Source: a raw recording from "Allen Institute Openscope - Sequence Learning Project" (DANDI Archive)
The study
Head-fixed mice on a running wheel passively watch three 2 s natural movie clips (A, B, C) while two-photon microscopy images visual cortical areas, before, during and after training on the fixed order A-B-C. It asks whether neurons come to predict a learned sequence.

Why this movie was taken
It is one of many recordings, not chosen for what it shows; clips and grey screen in random order, no earlier training on record, 4 min into the session. Awake male mouse 686381, 118 days, Cux2-CreERT2;Camk2a-tTA;Ai93; GCaMP6f in upper-layer excitatory neurons brightens when a cell fires. Single plane, lateromedial area (LM), 265 µm deep. Left: fluorescence, fixed contrast. Right: dF/F against each pixel's clip median, 0% black to +31% white, extra smoothing; flickering speckle is noise. 142 frames, 0-59.32 s, about 0.42 s apart, each averaging 4 raw frames; 1.21 µm pixels; motion-corrected by the authors, no bleaching correction. Onsets (s): A 8.8, 10.8, 32.9, 46.9, 48.9; B 2.8, 4.8, 14.8, 18.8, 20.8, 24.8, 30.8, 38.9, 44.9, 50.9, 52.9, 56.9; C 0.8, 22.8, 28.8, 34.9, 36.9, 58.9; grey -1.2, 6.8, 12.8, 16.8, 26.8, 40.9, 42.9, 54.9. Running speed 0 cm/s throughout.

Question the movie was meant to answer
Does fluorescence in this field change over the minute, where, and is any change related to clip or grey-screen onsets?

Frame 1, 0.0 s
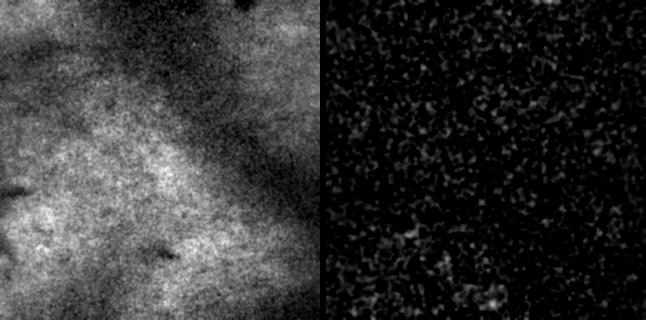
Upper-layer excitatory neurons of area LM, a higher visual area that receives strong input from V1, make up this tissue, filmed 265 µm down, probably in deep layer 2/3 or near layer 4. Their cell bodies sit in neuropil, a mesh of dendrites and axons too fine to resolve here. When a neuron fires, calcium enters through voltage-gated channels and binds GCaMP6f, which brightens within tens to hundreds of milliseconds and fades over several hundred more, so each averaged frame blurs individual spikes. The experiment asks whether these cells respond to clips A, B and C, which this mouse has not, on record, been trained to expect in order.

At this moment the mouse is stationary and viewing grey, 0.8 s before clip C. Labelled neuropil gives a diffuse glow with few distinct cell bodies. The broad dark oblique band is probably the shadow of a surface vessel absorbing light above the plane, and the small sharp gaps are probably vessels crossing it. Most tissue lies near its own median, so the population looks quiet. A few faint clustered patches in the lower part of the field rise slightly above the speckle and could be weak local activity, but one frame cannot establish that.

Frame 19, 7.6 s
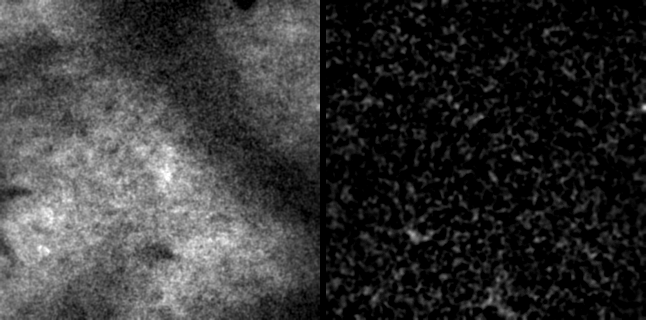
A few neurons now fire in brief, scattered bursts while most of the labelled population stays near baseline, which is typical sparse coding for upper-layer excitatory cells. Late in clip C (2.5 s) two compact, soma-sized spots brighten, and both are gone by 3.8 s. A soma in the upper corner lights just after B starts (2.9 s), goes dark, and lights again soon after the second B begins (5.0-5.5 s). A cell near the lower edge follows a later phase: it starts late in the first B (4.6 s), is brightest at 5.0 s as the clip restarts, and glows more weakly near the end of the second B (6.7 s). At 6.3 s, 1.5 s into that B, several separated cells light together, with a faint rise in the surrounding neuropil. Two of them, one in mid-field and one at the field edge below the vessel shadow, were also lit in the second half of the first B. By 7.6 s, 0.8 s into grey, they have faded, consistent with firing ending and calcium being cleared.

Several cells thus mark similar moments of B in both showings, as expected if each responds to a particular feature of the clip, but two showings cannot establish tuning. A spontaneous network fluctuation remains possible; running is excluded. Two faint lower patches from the earlier grey period reappear in this one, so they may be real, weak activity.

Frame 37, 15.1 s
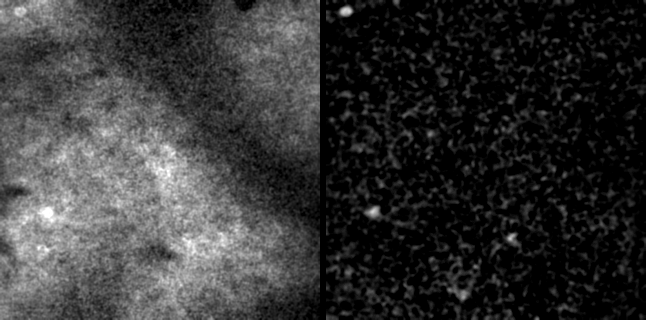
Different small groups of neurons fire in turn here, so activity stays sparse. Late in grey a diffuse rise builds from 8.0 s, and at 8.4 s several somata flare before clip A starts. One beside the vessel shadow still glows at 8.8 s, when other separated cells light and the neuropil is raised across the upper half of the field. This build-up preceded A, so it probably began as spontaneous or recurrent activity, although A could have recruited the later cells. By 10.1 s those cells are dark and others glow in the lower half. Late in A (10.5 s) two cells fire strongly, one of them beyond the shadow. In the repeat of A a different soma near the lower edge bursts at 12.2 s and has mostly faded by 12.6 s, so the two showings share no dominant cell. Grey at 13.9 s is quiet. The lower diffuse signal from 11.4 to 13.9 s probably reflects reduced neuropil activity, though blood flow or slight axial movement could contribute.

About 0.3 s into B, two somata brighten strongly, with weaker spots elsewhere. One is the upper-corner soma that also lit early in both previous B clips. It has now followed all three B onsets, which begins to look like a response to an early feature of B. The cell at the field edge below the shadow, active later in the earlier B clips, is not lit yet.

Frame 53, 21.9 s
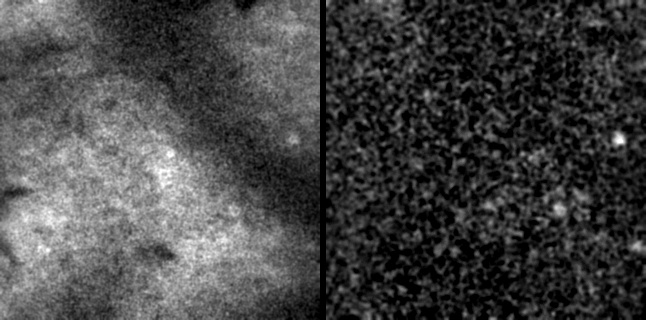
Individual neurons keep firing in brief bursts, and some now do so at a repeatable phase of clip B. The upper-corner soma fades by 16.0 s and lights again early in both further B clips, weakly at 19.4 s and strongly at 21.5 s, so it has followed all five B onsets. The lower-edge cell seen at 4.6-5.0 s fires again as B ends (16.8 s), lingers into early grey (17.2 s), and lights late in the next B (20.6 s). At 15.6 s, 0.8 s into B, a soma below the vessel shadow fires strongly; it lights again, more weakly, 1.1 s into the third B (21.9 s). One lower cell from the 6.3 s cluster also relights at 16.4 s, again about 1.6 s into B.

Other bursts ignore the clips. Late in grey (18.5 s) one cell fires hard enough to show in raw fluorescence and is still bright as B starts (18.9 s), which is late for a clip-offset response, so it is probably spontaneous or carried by recurrent input. About 1 s into B, one showing is almost quiet (19.8 s), while its immediate repeat (21.9 s) brings a soma beyond the vessel shadow and a diffuse field-wide rise. Shared neuropil input or an arousal shift could cause that rise, as could blood flow or axial movement. B therefore seems to set when certain cells fire while the strength varies; in mouse V1, repeated natural movies likewise evoke brief episodes with stable timing but changing gain (PMC8397750).

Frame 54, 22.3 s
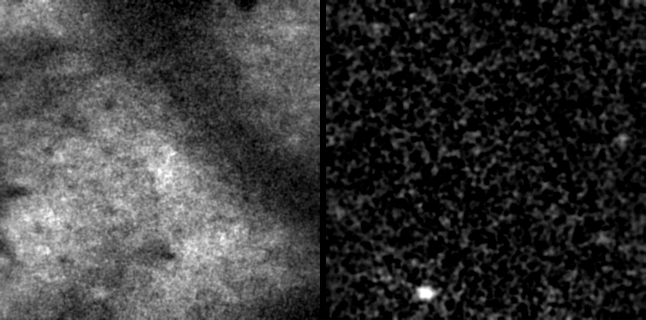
One neuron near the lower edge fires strongly 1.5 s into clip B, while the activity seen one frame earlier dies away. Its soma goes from near baseline to the brightest spot in dF/F within 0.42 s and is faintly visible in raw fluorescence, so it probably fired a short burst. Over the same interval the cell beyond the vessel shadow drops to a faint remnant, and the other somata sink into the speckle, as expected when a few spikes end and GCaMP6f releases its calcium.

Most of the field-wide rise is also lost within one frame. That is too fast for a slow change in blood volume, leaving a brief neuropil event or a small axial shift as likelier causes.

This soma lies where cells lit at 6.3 and 16.4 s, each 1.5-1.6 s into B, so the same neuron has probably fired late in three of five B showings. A feature late in the clip could drive it unreliably. It is a different cell from the lower-edge neuron that fires as B ends.

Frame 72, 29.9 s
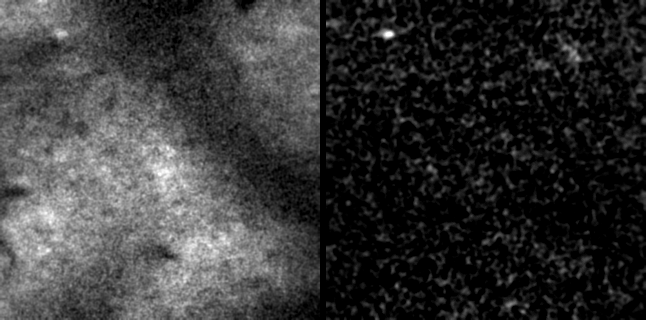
Some neurons again follow clip B, while others fire across clip boundaries. The lower-edge cell that fired near the end of earlier B clips lights at 22.7-23.1 s, running into C. After the next B it gives its strongest burst so far, at 26.9 s as grey begins, with a ring in raw fluorescence that fits GCaMP6f excluded from the nucleus. It has now fired around the end of all six B clips, whatever followed, so a late feature of B or the clip's offset could drive it. The upper-corner soma lights at 25.2 s, after the sixth B onset in a row.

The soma beyond the vessel shadow, a faint remnant in late B, flares 0.8 s into C (23.6 s), so it is not exclusive to B. Late in that C (24.4 s) a mid-field soma brightens weakly where one fired late in the first C (2.5 s). Two separated somata fire strongly around 24.8 s, which averaging cannot assign to the end of C or the start of B; one stays lit until 25.7 s. By 26.1 s nearly all are quiet. A cell at the field edge beyond the shadow lights 0.5 s into grey; it is not the edge cell that fired in the first two B clips.

A soma near the upper edge lights at 28.6 s, late in grey, and stays bright across C onset to 29.9 s. GCaMP6f should mostly decay over that gap, so continued firing is likely, and because it began in grey, C did not trigger it.

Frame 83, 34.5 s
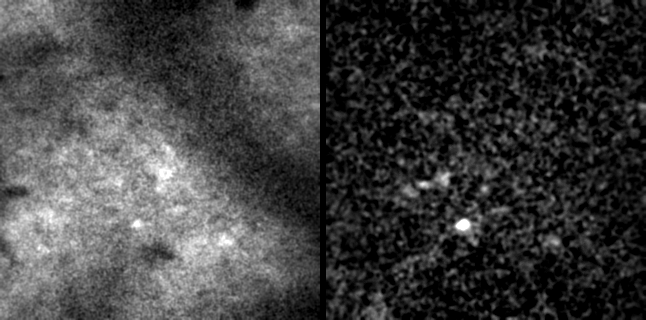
Individual neurons continue to take turns firing, and clip B again recruits its early cell, this time weakly. The upper-edge soma fades to a remnant by 30.7 s, when another cell flashes at the end of C; the mid-field soma that fired late in earlier C clips glows faintly at 30.3-30.7 s. The upper-corner soma lights weakly at 31.1-31.6 s, after its seventh B onset. At 31.6 s, 0.8 s into B, a cell near the lower corner brightens strongly, its ring shape in raw fluorescence fitting GCaMP6f excluded from the nucleus. It is almost gone 0.42 s later, suggesting a short burst. The lower-edge cell that fired around the end of the first six B clips stays dark this time.

Diffuse signal is high 0.8-1.2 s into this B, then just before A the whole field falls below its median with no cell lit, and recovers by 33.7 s. Changing neuropil input or axial movement could cause that swing. A soma glows 0.8 s into A, dims at 34.1 s while two other mid-field cells light, and by 34.5 s is the brightest cell, with three weaker neighbours. That pattern suggests two separate bursts more than one steady build-up. A late feature of A might drive it, but earlier A clips lit other cells at this phase, so spontaneous firing remains possible.

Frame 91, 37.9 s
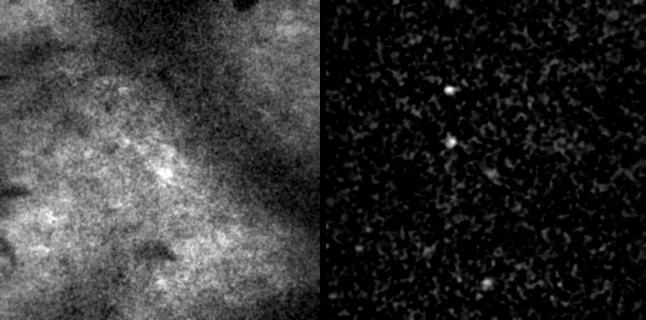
A new handful of neurons fires in each half-second or so, with one cell recurring late in clip C. The late-A cell fades to a weaker spot by 34.9 s, as expected when a burst ends and calcium is cleared. Two other somata light in that frame, which averaging cannot assign to late A or C onset.

At 35.8 s, 0.9 s into C, a soma and an elongated neighbour flare at the margin of the vessel shadow, bright enough to show in raw fluorescence. They probably represent two cells, or one cell with nearby neurites, and have mostly faded by 36.6 s. The mid-field soma that brightened late in earlier C clips (2.5, 24.4 s) then lights at 36.6 s and still glows as the repeat starts (37.0 s), so its timing within C is becoming consistent.

At the matching phase of the repeat (37.9 s) the pair beside the shadow is silent. Two other somata light instead, while a lower-edge cell glows for a second frame. The cell beyond the shadow that flared 0.8 s into the C at 22.8 s lies about 70 µm from this pair, so the pair's response has been seen in only one showing. Adaptation to immediate repetition could silence it, but spontaneous firing or trial-to-trial variability explains the mismatch equally well.

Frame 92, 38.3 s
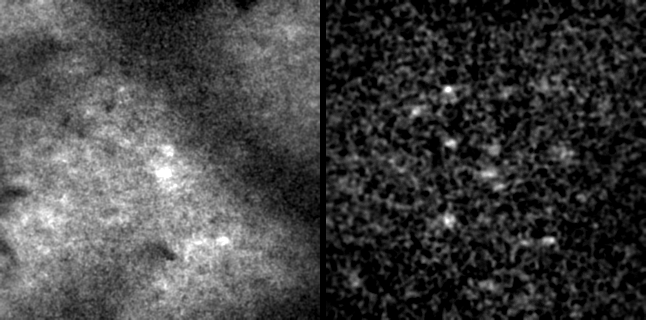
Calcium signal rises in many places at once 1.4 s into the repeated clip C, suggesting a brief, shared increase in activity. At least five compact spots appear or strengthen within 0.42 s, including a group beside the vessel shadow and a pair farther down that shows in raw fluorescence, while the neuropil rises diffusely. One of the brightest is the mid-field soma that fired late in earlier C clips (2.5, 24.4 and 36.6 s). Its return at the same phase supports a response to a late feature of C for that cell, whatever the others are doing.

The two somata lit at 37.9 s persist but look smaller, and the lower-edge cell has nearly faded, consistent with calcium clearance. The pair at the shadow margin that flared in the previous C stays dark, so it was not merely delayed. Shared visual or recurrent input, or a change in arousal, could lift many cells and the neuropil together. The small vessel gap near the lower edge looks narrower, but its outline varies as much between other frames, so it gives no clear evidence of a plane shift; a slight one cannot be excluded.

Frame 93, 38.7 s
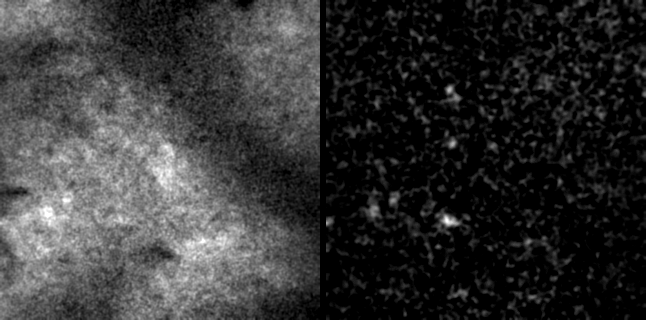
The brief, widespread signal collapses as clip C ends, leaving a few neurons lit. The neuropil glow sinks, and the spots beside the vessel shadow and the lower pair nearly vanish within 0.42 s. That speed fits short bursts ending and GCaMP6f releasing calcium, although a slight focus change cannot be excluded.

Three somata stay lit through the change, so their signal is hard to blame on movement. The upper two weaken, as expected when firing slows. The lowest is the mid-field soma that has fired late in earlier C clips; it stays bright and looks broader 1.8 s into this one, suggesting continued firing or slow indicator decay. Two neighbouring spots on the side away from the vessel shadow brighten and show in raw fluorescence. They are probably newly active cells. Because they light before B begins, or at its very edge, they give no clear evidence of a response to B.

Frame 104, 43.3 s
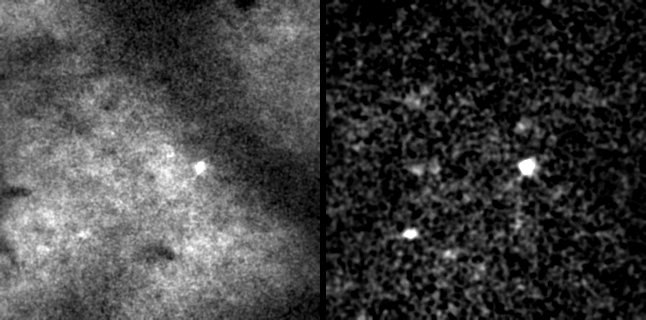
After a quiet spell that begins before grey, three neurons fire strongly without any scheduled change in the picture. Just after B starts (39.1 s) several somata light, including, weakly, the upper-corner cell that has followed every earlier B onset; later in B (39.5 and 40.4 s) only a few different cells glow. The field has sunk below its median by 40.8 s, late in B, and stays low through 42.9 s. Loss of the clip therefore cannot have started the decline, though it may prolong it; blood flow or axial position could contribute.

Within that lull, an upper-edge soma goes from faint at 41.7 s to intensely bright at 42.1-42.5 s, weakens at 42.9 s and is dark by 43.3 s. It is the cell that fired from 28.6 s, late in grey and on into C. A soma beside the vessel shadow then flares, clear in raw fluorescence, with a faint streak below that might be its dendrite. A lower cell, weakly lit at 41.7 s, also brightens sharply. It sits where faint patches glowed in grey at 0.0 and 7.6 s, so it may favour grey, though weakly.

One grey period simply follows another at 42.9 s, so these bursts are probably spontaneous or recurrent. The accompanying diffuse rise may be neuropil activity or slight axial movement, but movement alone is unlikely to produce the strongest flashes.

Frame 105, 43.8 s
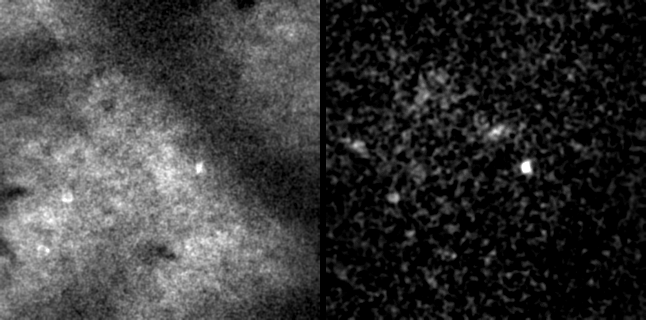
Firing passes to other neurons 0.9 s into the second grey period, while one of the two latest strong bursts outlasts the other. The soma beside the vessel shadow is still intensely bright in both dF/F and raw fluorescence, though its lit area has shrunk, as expected when firing slows and GCaMP6f releases calcium. The lower cell has collapsed to a faint remnant within the same 0.42 s, so it probably fired fewer spikes, or shifted partly out of focus.

The faint streak below the shadow-side soma is gone. A thin dendrite can clear calcium faster than its soma, but noise or a focus shift fits equally well, so its identity stays unconfirmed.

Elsewhere, a soma on the side away from the shadow lights weakly, with a ring in raw fluorescence that fits nucleus-excluded indicator. It is one of the cells that fired at 24.8-25.7 s around a change from C to B, so it is not tied to one clip. An elongated patch near the shadow margin and a spot at the far field edge also brighten. With the screen unchanged, this turnover is probably ongoing spontaneous or recurrent activity.

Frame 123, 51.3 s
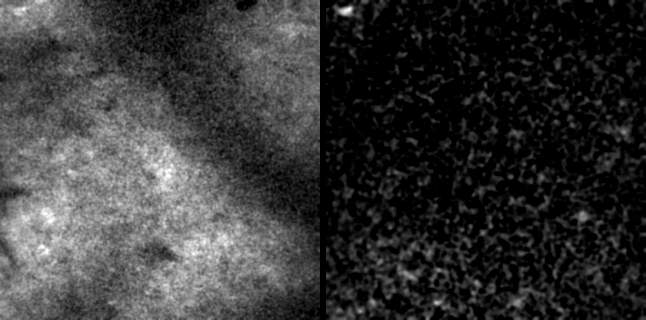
Firing continues through the rest of grey, then a few neurons light one or two at a time, some at familiar phases of clip B. At 44.2 s the patch near the shadow margin and the soma away from the shadow both brighten strongly. The soma beside the vessel shadow is dark by 45.0 s, as expected after its burst ends and calcium clears. At 45.4 s, 0.5 s into B, the soma away from the shadow fires hard again, so it spans grey and B, and the upper-corner soma lights as after every earlier B onset. The weak lower spot at 46.3 s, 1.4 s into B, sits where a cell fired late in B at 6.3, 16.4 and 22.3 s. The field then sinks below its median late in B (46.7 s) and stays low at 47.5 s, 0.6 s into A. Reduced neuropil input could explain this, as could blood flow or axial position.

Late in that A (48.8 s) two somata light, the stronger clear in raw fluorescence. Two others fire early in the repeat (49.2 s), and by 50.1 s different cells glow, including one beyond the shadow and one near the lower edge. Without matching phases this cannot test reliability, but it shows no sustained A-driven group.

At 51.3 s, 0.4 s into B, those cells have faded and the upper-corner soma fires strongly, following the tenth B onset in ten. An early feature of B is now its likeliest drive. The diffuse rise confined to the lower field could be local neuropil activity.

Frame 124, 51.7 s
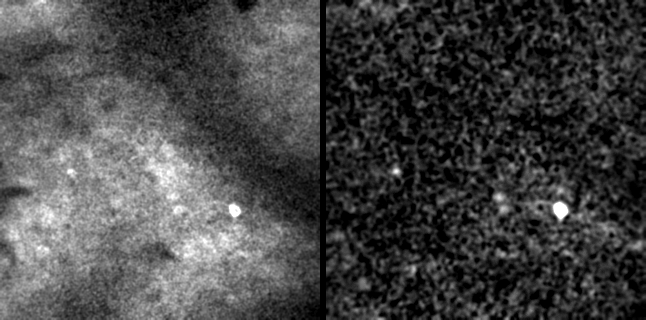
One neuron below the vessel shadow fires the most intense burst of this stretch, 0.8 s into clip B. Its soma goes from indistinguishable from background to saturating both dF/F and raw fluorescence within 0.42 s, probably because several closely spaced spikes load it with calcium. It is a different cell from the weak spot nearby at 51.3 s, which has faded. A faint streak running from the soma could be a dendrite filling with calcium, but it barely exceeds the speckle.

The same soma fired strongly 0.8 s into the B at 14.8 s, more weakly 1.1 s into the B at 20.8 s, and faintly at that phase of the first B. It has thus lit about a second into four of ten B clips, while the cell that burst at 31.6 s lies elsewhere. A feature of B could drive it with a gain that varies greatly between showings.

The upper-corner soma has largely faded, so its burst was short, while a single cell away from the shadow and a close pair brighten more modestly. Diffuse signal also rises field-wide, as at this phase at 15.6, 21.9 and 31.6 s. Shared visual drive to the neuropil would explain that, but arousal or a slight plane shift is not excluded.

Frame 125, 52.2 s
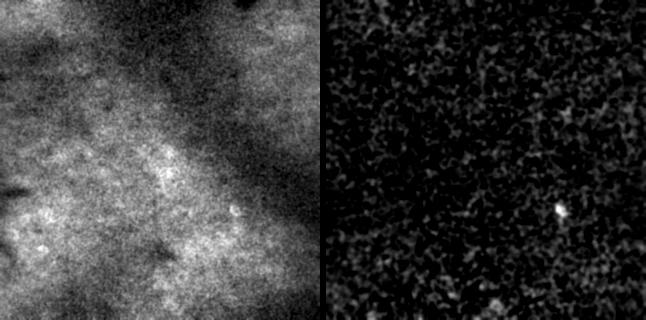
The neuron below the vessel shadow has stopped firing or slowed sharply, and its calcium is now being cleared. Its soma is still the brightest point in dF/F but has shrunk, and raw fluorescence has dropped from a saturated spot to a small ring, which fits GCaMP6f excluded from the nucleus. Much of this loss within 0.42 s fits the indicator's decay, but the saturated peak prevents measuring a rate. A faint tail persists below the soma and could be a proximal dendrite, while the earlier sideways streak is gone, so that was more likely noise or brief neurite signal.

The single cell away from the shadow and the close pair have sunk into the speckle, and the neuropil has dimmed across most of the field, through reduced input or a small focus shift. Only weak patches near the lower edge rise. Now 1.3 s into B, LM is nearly quiet, as at the same phase at 26.1 s, so this B has recruited its cells briefly, without a sustained population response.

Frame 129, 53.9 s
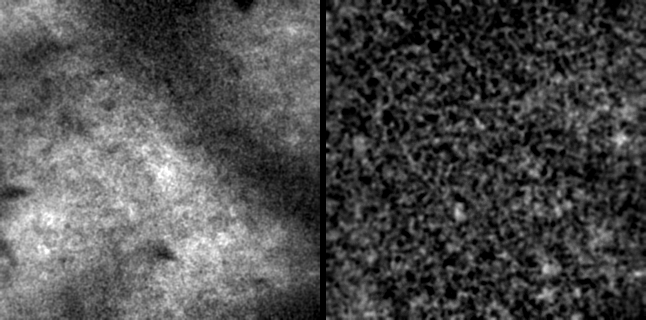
The upper-corner neuron fires strongly soon after clip B repeats, having now lit after every one of eleven B onsets, which makes a response to an early feature of B very likely. It glows faintly at 53.0 s, about 0.1 s after onset, saturates dF/F 0.5 s into the clip and shows in raw fluorescence, then has mostly faded by 53.9 s. It has been dark in the frame before each B and has not fired comparably after A, C or grey onsets. Its strength varies, from barely detectable at 39.1 s to saturating here, so timing is more reliable than gain.

The neuron below the vessel shadow is already dark at 52.6 s, when the whole field has dipped below its median. About a second into the repeat it lights only weakly, so its burst at 51.7 s recurred at the same phase with far less calcium. The cell beyond the shadow also relights, as it did 1.1 s into B at 21.9 s.

At 53.9 s, 1.0 s into B, neuropil signal makes its strongest field-wide rise of the minute. Rises also came near this phase at 15.6, 21.9, 31.6 and 51.7 s, but not at 19.8 s. It scales with local tissue brightness, so stray screen light is unlikely. Shared visual input to the neuropil is the simplest cause, but arousal or axial movement remains possible.

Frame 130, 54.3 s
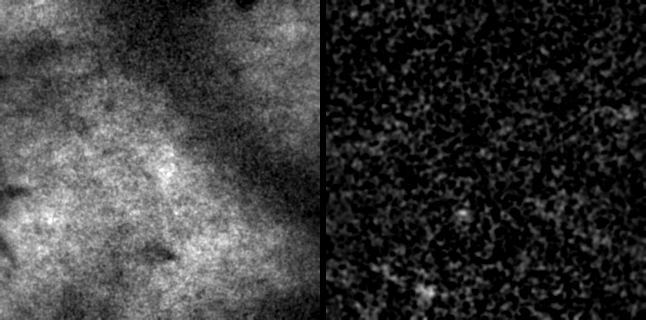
The field-wide signal falls most of the way back toward its median within one frame, 1.4 s into the repeated B, leaving two compact spots. One, in the middle of the field, was already lit and stays weakly bright, so its calcium probably has not yet cleared. The other, near the lower edge, brightens against the falling background, which suggests new firing. Other weak spots are lost in the speckle.

The neuropil rise at 53.9 s therefore lasted only briefly. Grey does not begin for another 0.6 s, so loss of the clip cannot explain the fall. A wave of visual input that peaks about a second into B and then wanes would explain it, as could a change in axial position.

The lower-edge soma lies where a cell lit at 6.3, 16.4, 22.3 and 46.3 s, each time 1.4-1.6 s into B. The same neuron has probably now fired at this phase in five of eleven B clips, so a late feature of B is a better explanation than chance, with many failures.

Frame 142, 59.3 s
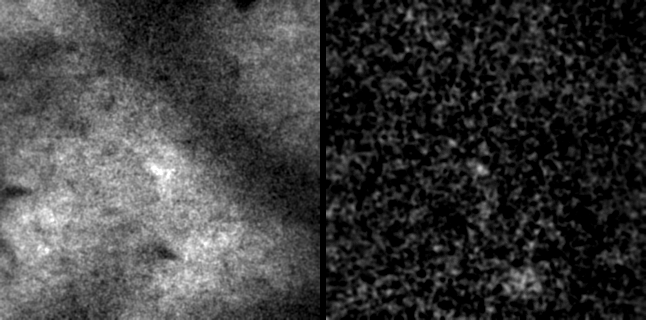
The population falls silent around grey onset, then individual neurons resume firing, one of them again locked to clip B. At 55.1-55.5 s, early in grey, nearly the whole field is below its median with no cell lit. The decline had passed the median by 54.7 s, before grey, and earlier B clips ended with a similar dip whatever followed, so the late part of B is a better explanation than loss of the picture, although grey may prolong it.

Late in grey (56.8 s) a lower-edge neuron fires, visible in raw fluorescence. It sits apart from the one lit at 54.3 s. The upper-corner soma then lights 0.3 s into the next B (57.2 s) and is nearly dark at 57.6 s, completing responses to all twelve B onsets. At 1.6 s into B the late-B cell near the lower edge stays dark, as in several earlier showings, while a cell at the far edge beyond the vessel shadow flares, with two weaker somata.

By 0.4 s into C those spots are gone, and a soma beside the shadow and a diffuse lower patch glow. Over the minute, activity remains sparse and brief, much of it unrelated to the screen, but a few neurons fire at fixed phases of a clip.

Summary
In mouse LM, upper-layer excitatory neurons fire sparsely. Spikes admit calcium, GCaMP6f brightens, and the soma dims as firing stops and calcium is cleared. Over this minute, single cells or small groups took turns, most bursts fading within about a second, and a few fired repeatedly at one phase of a clip. An upper-corner neuron lit 0.1-0.8 s after all twelve B onsets, weakly in three. A mid-field neuron lit late in all five completed C clips (strongest at 2.5 and 38.3-38.7 s, faint at 30.3-30.7 s). A lower-edge neuron fired around the end of the first six B clips (peak 26.9 s) and none of the last six. Another lower-edge cell fired 1.4-1.6 s into five B clips (22.3 s), and one below the vessel shadow about a second into five, most intensely at 51.7 s. Other strong bursts came in unchanged grey (42.1-44.2 s). On average, diffuse signal rose about 2% near 1 s into B and dipped by its end. Fluorescence showed no lasting drift.

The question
Answered in part. Fluorescence changes mainly in scattered somata, briefly, plus small diffuse neuropil changes. Some changes are related to clips: the upper-corner neuron follows every B onset and no other, the mid-field neuron marks late C, and the field-wide rise and dip follow B more closely than shuffled clip labels do. The B dips begin before grey, so loss of the picture does not start them. No consistent response to A or to grey onset is shown, and many bursts match no onset or recur in different clips (the cell at 24.8-25.7 and 43.8-45.4 s). Movement and arousal are not excluded for the diffuse signal, and exact latencies are blurred by averaging. Clips came in random order, so sequence learning cannot be assessed here.

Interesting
1. Cells that mark moments of a clip: early B (2.9 to 57.2 s), late B (22.3 s) and late C (38.3 s). Each probably responds to a particular feature, with stable timing and variable strength. Confidence is high for early B and late C, moderate for late B. In a recording of this field five days later, during training, the late-B and late-C positions fired at the same phases in most showings, while the corner position showed no B response. Track these cells at the raw frame rate, with gaze position.

2. A lower-edge neuron that stops responding around the end of B after six showings (26.9 s the last). This could be adaptation, changing arousal or a small focus change. The pattern is clear, its cause is not. Compare with pupil size and with later blocks of B.

3. A field-wide rise near 1 s into B, then a dip (15.6, 21.9, 53.9 s). It scales with local brightness, against stray screen light, and may be shared input to neuropil. Confidence in the timing is moderate, lower in the cause. Record a calcium-insensitive red marker to separate movement and absorption from calcium.

